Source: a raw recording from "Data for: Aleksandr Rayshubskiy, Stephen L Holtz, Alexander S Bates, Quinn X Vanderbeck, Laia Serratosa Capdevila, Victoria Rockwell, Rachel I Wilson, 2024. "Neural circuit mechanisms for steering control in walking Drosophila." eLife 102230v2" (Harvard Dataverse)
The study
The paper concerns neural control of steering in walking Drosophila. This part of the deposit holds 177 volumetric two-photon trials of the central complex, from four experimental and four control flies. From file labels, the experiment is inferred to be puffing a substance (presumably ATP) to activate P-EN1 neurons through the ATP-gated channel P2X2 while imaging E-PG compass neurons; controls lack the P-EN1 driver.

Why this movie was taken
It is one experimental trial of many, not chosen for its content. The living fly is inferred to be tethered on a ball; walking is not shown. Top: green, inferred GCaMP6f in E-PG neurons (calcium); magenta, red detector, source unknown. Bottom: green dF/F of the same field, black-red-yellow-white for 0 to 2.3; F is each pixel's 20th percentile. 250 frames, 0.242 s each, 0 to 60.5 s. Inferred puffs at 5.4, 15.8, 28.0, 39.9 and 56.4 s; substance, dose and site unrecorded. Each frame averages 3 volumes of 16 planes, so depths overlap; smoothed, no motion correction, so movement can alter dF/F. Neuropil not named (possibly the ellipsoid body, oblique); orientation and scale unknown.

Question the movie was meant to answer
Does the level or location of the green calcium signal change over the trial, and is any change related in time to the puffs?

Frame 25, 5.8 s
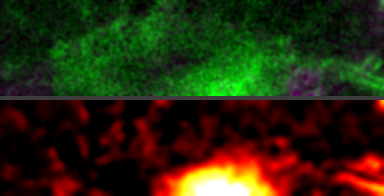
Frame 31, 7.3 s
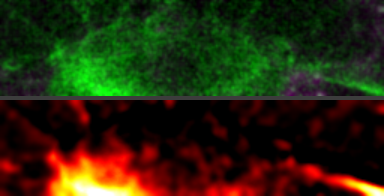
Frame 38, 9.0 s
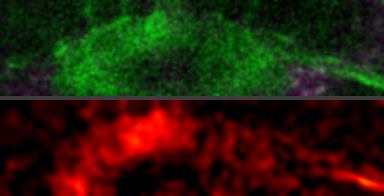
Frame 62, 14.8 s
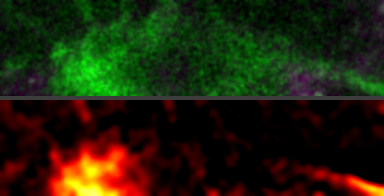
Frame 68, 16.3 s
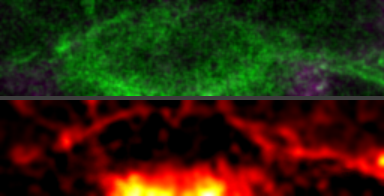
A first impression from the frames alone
Puffs impose a location: different starting bumps converge on the same lower sectors. Frames: crown bumps (puffs 1, 3), first-limb bumps (2, 5) and an almost absent bump (4) are all followed within 0.7 s by strong lower-sector GCaMP signal, often above dF/F 2. At 5.6 and 56.9 s old and new patches coexist. Established: natural P-EN input shifts the bump relative to its current place. Inference: the puff probably excites a spatially fixed subset of P-EN1 cells and writes an absolute position, competing with the resident bump. The summary reports this; it remains the clearest puff-linked effect.

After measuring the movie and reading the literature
Puffs send the fly's compass to one spot
In two flies, all 20 puffs meant to excite turn-signalling neurons were followed by the internal compass moving to the same part of its ring wherever it had pointed before, a regularity the authors themselves state in their Methods.

The fly's compass is a patch of activity, the bump, on a ring of E-PG neurons. P-EN neurons normally push it round from wherever it is. The first reader saw puffs send the bump to one lower part of the ring from different starts, and proposed that the puff sets a location. Both parts hold, within limits.

What could not be tested comes first. No movie moves the pipette, P-EN1 cells are not imaged, the unpuffed fly 19 trial was unusable, and only one control movie was opened. The local P-EN1 cause is therefore inferred.

In four movies of two flies, 20 of 20 puffs end in one image zone (25-80 degrees), where 0 of 20 started. In the main movie starts are scattered (R 0.51) and ends are tight (R 0.97); the jump varies by 86 degrees and the endpoint by 14. A constant rotation would give the reverse. Fly 17 trial 33 is the sharpest case; trial 06 cannot tell the models apart, because its starts were already alike. The driver-free control ends there in 2 of 7 puffs, one strongly, with no overall convergence (R 0.39).

Several measurements pull the other way. In the control, every one of the brightest inter-puff frames lies in this zone, so it can be favoured spontaneously. In the experimental movies none do, and every puff exceeds the highest inter-puff value. In the earliest window puff 3 has not yet moved, and main R falls to 0.58. The pooled slope, 0.06, is small but nominally above zero. A deeper crop shifts the measured angle by tens of degrees, though the clustering remains (main R 0.91). The endpoint is thus a zone on a cropped, oblique ring, not a calibrated heading.

Could processing have made it? Averaging three volumes can produce the single frames with two patches, so competition between bumps is not claimed. Clustering survives without dF/F division and with a moved ring centre. Lateral shifts and red changes are small; movement in depth is not excluded.

The explanation is ordinary for this preparation. The source paper puffed ATP onto P-EN1 dendrites, saw the bolus at the centre of the bridge, and wrote that 'the bump tended to jump to the same location in every trial', timing puffs to enlarge jumps. That timing explains why no start lies in the zone; it does not make the endpoint constant.

The finding is real and repeats in both experimental flies seen. It is in the source paper (PMC12279373). The addition is a near-zero slope in two flies. A two-lobed onset in 3 of 5 main puffs was not found in the passages read and is weakly supported. Interest is low.

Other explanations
Fixed rotation (about 0.03). Against: slopes near 0 and jump SDs of 86, 65 and 152 deg against post SDs of 14, 3 and 8 deg in main, t18 and t33. Fly17 t06 cannot discriminate (starts R 0.98, jump SD 10 against post SD 4).

Driver-independent or sensory puff response (about 0.03). For: 2 of 7 control puffs end in the zone, one of them strongly (puff 3: 72 deg, peak 1.68). Against: no convergence overall (R 0.39, p = 0.77), 6 of 7 peaks at most 0.5; the paper calls control jumps rare and likely coincidental.

Spontaneous preference plus chosen timing (about 0.05). For: in the control all of the brightest 10% of inter-puff frames lie in the zone, and 45% of all inter-puff frames; experimenters timed puffs to enlarge jumps, and 0 of 20 experimental starts lie in the zone. Against: in the four experimental movies none of the brightest 10% of inter-puff frames lie there, only 3-12% of inter-puff frames do, and every puff exceeds the highest inter-puff value of its movie. Post-puff rebounds within 2.9 s were excluded from that baseline.

Movement, focus, dye, or averaging (about 0.03). Against: small lateral shifts (up to 0.8 px in fly 17), small red changes, the crown dims while lower sectors brighten. Axial movement is not excluded.

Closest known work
Nearest: PMC12279373 (opened, passages), the source paper. Same experiment, same stated common jump location, same control logic. Left as new: only a number for independence from the starting position, in two flies.

PMC5440168 (opened, passages): P-ENs drive E-PGs and an anatomical offset rotates the bump. Differs: the passages read show no local puffing and no fixed endpoint.

PMC10881397 (opened, passages): ATP and P2X2 at the bridge, but in PFL2 cells, changing steering. PMC10881393 was seen in search only.

Green et al. 2019 is credited by the source paper for the method and for bump jumps. PMC6320684 and PMC7688015, ids recalled from memory, are not in the open collection and were not read.

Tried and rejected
Fixed rotation: rejected by slopes and jump variance in 3 of 4 experimental movies; the fourth (t06) cannot tell. Chance: main p = 0.002 (random times) and 0.012 (shift); fly17 t33 is weakest for clustering (0.03 and 0.045, four puffs); the shift null is limited by few, spaced puffs. Analysis choices: ring centre, window and undivided green tested; the endpoint angle is not robust to a deeper crop, and the earliest window misses puff 3. Correction to my first draft: '4 of 5 above 2' is 3 of 5 in the early window and 5 of 5 within 7 frames; also, I had said experimental peaks exceed non-puff values in controls, which is withdrawn, since dF/F is not comparable between flies. Two-bump competition: not claimed. Not run: moved pipette, same-fly unpuffed trial, second control fly (five openings used). Searches in checks added no closer case.

